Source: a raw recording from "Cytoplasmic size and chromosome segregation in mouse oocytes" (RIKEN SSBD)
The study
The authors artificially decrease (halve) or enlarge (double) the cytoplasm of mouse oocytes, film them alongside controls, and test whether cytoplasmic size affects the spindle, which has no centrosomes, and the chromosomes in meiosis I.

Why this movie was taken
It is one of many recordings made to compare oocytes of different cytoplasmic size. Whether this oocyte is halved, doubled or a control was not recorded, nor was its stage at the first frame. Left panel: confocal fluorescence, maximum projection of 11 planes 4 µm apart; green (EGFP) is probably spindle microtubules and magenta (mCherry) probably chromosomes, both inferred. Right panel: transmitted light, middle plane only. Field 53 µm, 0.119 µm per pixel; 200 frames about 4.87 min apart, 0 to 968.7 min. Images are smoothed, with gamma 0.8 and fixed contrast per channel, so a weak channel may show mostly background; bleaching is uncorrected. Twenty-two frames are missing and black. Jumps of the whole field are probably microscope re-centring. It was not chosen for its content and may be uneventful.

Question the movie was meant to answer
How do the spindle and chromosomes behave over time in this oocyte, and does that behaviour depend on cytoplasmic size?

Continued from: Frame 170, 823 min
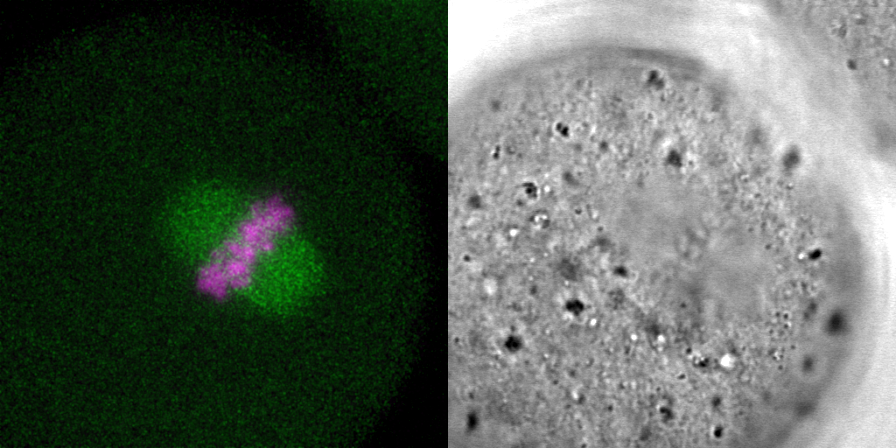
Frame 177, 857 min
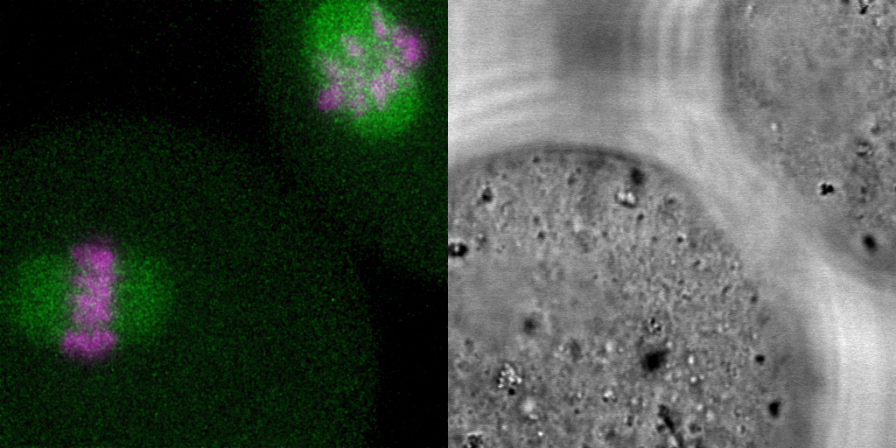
The oocyte holds its metaphase II arrest. Its presumed chromosomes stay in one plate about 14 µm across, with no sister separation and no straggler, between two clear spindle halves totalling about 19-20 µm. The plate briefly broadens at 828 min into visible rods parallel to the spindle axis, then is narrower again at 832 min. A five-minute reversal suits tilt better than lost and regained attachments.

The spindle and plate turn together by about 30° from 837 to 857 min. The spindle also moves across the cell profile, ending about 4 µm farther from the cortex facing the neighbouring cell but nearer the adjoining cortex, while organelles rearrange, so the oocyte is probably still rolling.

The neighbour, brought into view as the field shifts, is also in M phase: it has a compact spindle with chromosomes spread in a loose, perhaps tilted, band. Its edge fits a cell about 57-59 µm across, matching the followed oocyte and twice the width of the polar body, so it is another oocyte.

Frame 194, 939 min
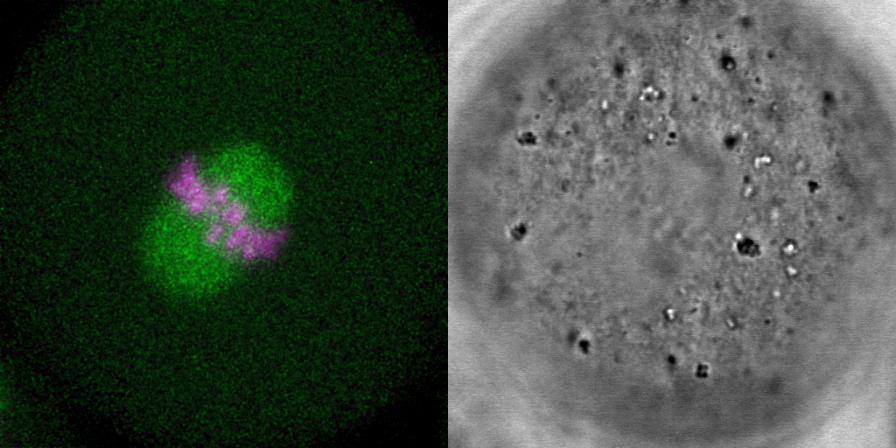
The followed oocyte holds its metaphase II arrest through 925 min, its last clear view here: its presumed chromosomes stay in one plate that swings back and forth by up to about 50° and looks narrow at 896 min and broader by 925 min, as in earlier episodes of rolling and tilt. No sister sets separate, so Emi2 probably still restrains APC/C.

At 939 min the field has jumped, and the centred cell is almost certainly the neighbour, whose brighter spindle and plate orientation match those at 925-930 min. This cell also holds its chromosomes together. Their loose band at 857 min becomes a clearer plate by 910-925 min, through better alignment or tilt, while plate and spindle turn by roughly 100°, so this oocyte probably rolls too. Its spindle is about 20 µm long, and its plate, about 15-16 µm across, overhangs the spindle sides. Its meiotic stage is unknown.

The neighbour is about 58-59 µm across, far too large to be the polar body and the same size as the followed oocyte. Both cells stay in view together from 857 to 930 min, so they are not confused with each other. Two oocytes of equal, small size fit one halved group, though the label is not recorded.

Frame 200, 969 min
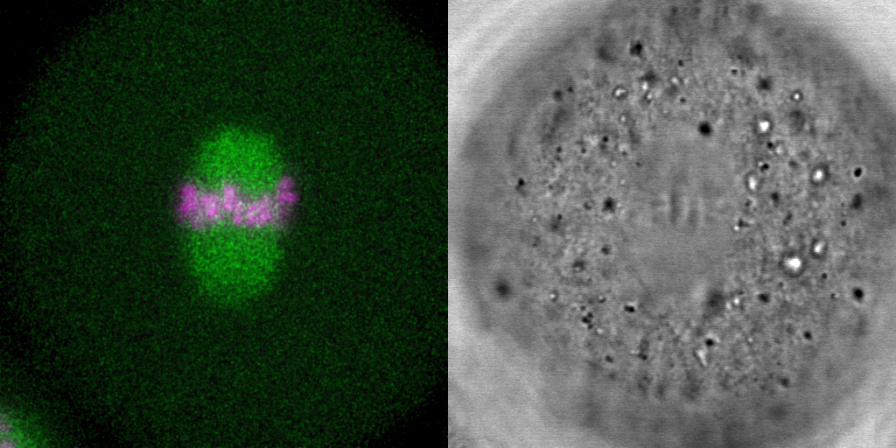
The centred cell, the neighbouring oocyte, holds at metaphase through the end of the recording: its presumed chromosomes stay in one plate and no sets separate. Its bipolar spindle keeps a length of about 20-21 µm, so microtubule growth, sliding and loss probably remain balanced. The plate and spindle turn together by about 40°, mostly in two steps, 939-944 and 954-959 min, while organelles also rearrange. The whole cell is therefore probably rolling.

A chromosome displaced slightly toward one pole at 944 min can no longer be singled out by 959 min, and the plate's span falls from about 16 to 14 µm. Better alignment may contribute, but a tilted view would do the same. Rods parallel to the axis become clear in transmitted light, fitting chromosome pairs under opposing pulls; they could be bivalents or sister pairs, so the stage stays unresolved.

Part of another cell's spindle appears at the edge, on the side where the oocyte followed earlier lay, so it is probably that cell. With the size class unrecorded and no matched control, this recording alone cannot show size dependence.

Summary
The oocyte segregates chromosomes on spindles it builds without centrosomes, and its cortex must pinch off one chromosome set. It leaves prophase by breaking down its germinal vesicle at 10-15 min. Presumed microtubules gather around the chromatin by 34 min, and a spindle about 30 µm long stands by 97-102 min before settling at 23-24 µm. Bivalents congress by about 195-219 min but stay ragged through metaphase I. Anaphase I begins between 428 and 433 min, after probable checkpoint silencing and separase activation, and the sets are 20 µm apart by 438 min. They reach about 31 µm while two cortical lobes compete, and one becomes a large polar body, with the furrow tightening by 492 min. The bridge thins to a thread at 516 min and breaks at about 521 min; new spindles carry separate chromosomes by 531 min. No nucleus reforms: the oocyte aligns its meiosis II chromosomes by 623-633 min and holds metaphase II, probably through Emi2, to about 925 min. From 939 min the centred cell is a neighbouring oocyte of the same size; it stays in metaphase.

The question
The movie partly answers the question. It shows well how the spindle and chromosomes behave: assembly and congression (34-307 min), a long metaphase I (to 428 min), homologue separation without a lasting laggard (433-448 min), and metaphase II alignment and hold (623-925 min). It does not answer whether behaviour depends on cytoplasmic size. The size class is unrecorded and there is no matched control. The oocyte's diameter, 59-60 µm before division and about 58 µm after, is roughly half the volume of a usual 70-80 µm mouse oocyte (PMC4728387), which favours halving with moderate confidence. Tilt and rolling also blur spindle lengths and alignment, the projection can hide misalignment, and the change of cell makes the last frames unsafe for comparison.

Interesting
1. The oocyte raises two lobes by 472 min, then absorbs one by 487 min, and the set that was innermost at 448 min ends in the polar body. Both chromosome sets may activate cortex when neither is firmly anchored. The lobes and the swap are clear; the cause is a guess. Test by imaging F-actin, myosin II and Ran-GTP, with whole-cell volumes, with and without Formin-2 or the zona.

2. The polar body, about 27-28 µm across, builds a spindle about 20 µm long by 550-570 min, near the oocyte's 18-23 µm despite roughly ninefold less volume. Chromosomes may set spindle length more than cytoplasm does, although the polar body's chromosomes stay scattered at 589 min. Confidence is moderate, given tilt. Test with 3D measurements across polar bodies of varied size.

3. The cortex looks smooth in the imaged plane at 433 min, when the sets are already 10 µm apart, and is lobed five minutes later. Protrusion after anaphase onset fits the CDK1-inactivation pathway known in mouse oocytes (PMC6168559). Confidence is moderate, because only one transmitted-light plane was imaged. Test with a membrane marker in 3D and a cyclin B reporter at one-minute intervals.

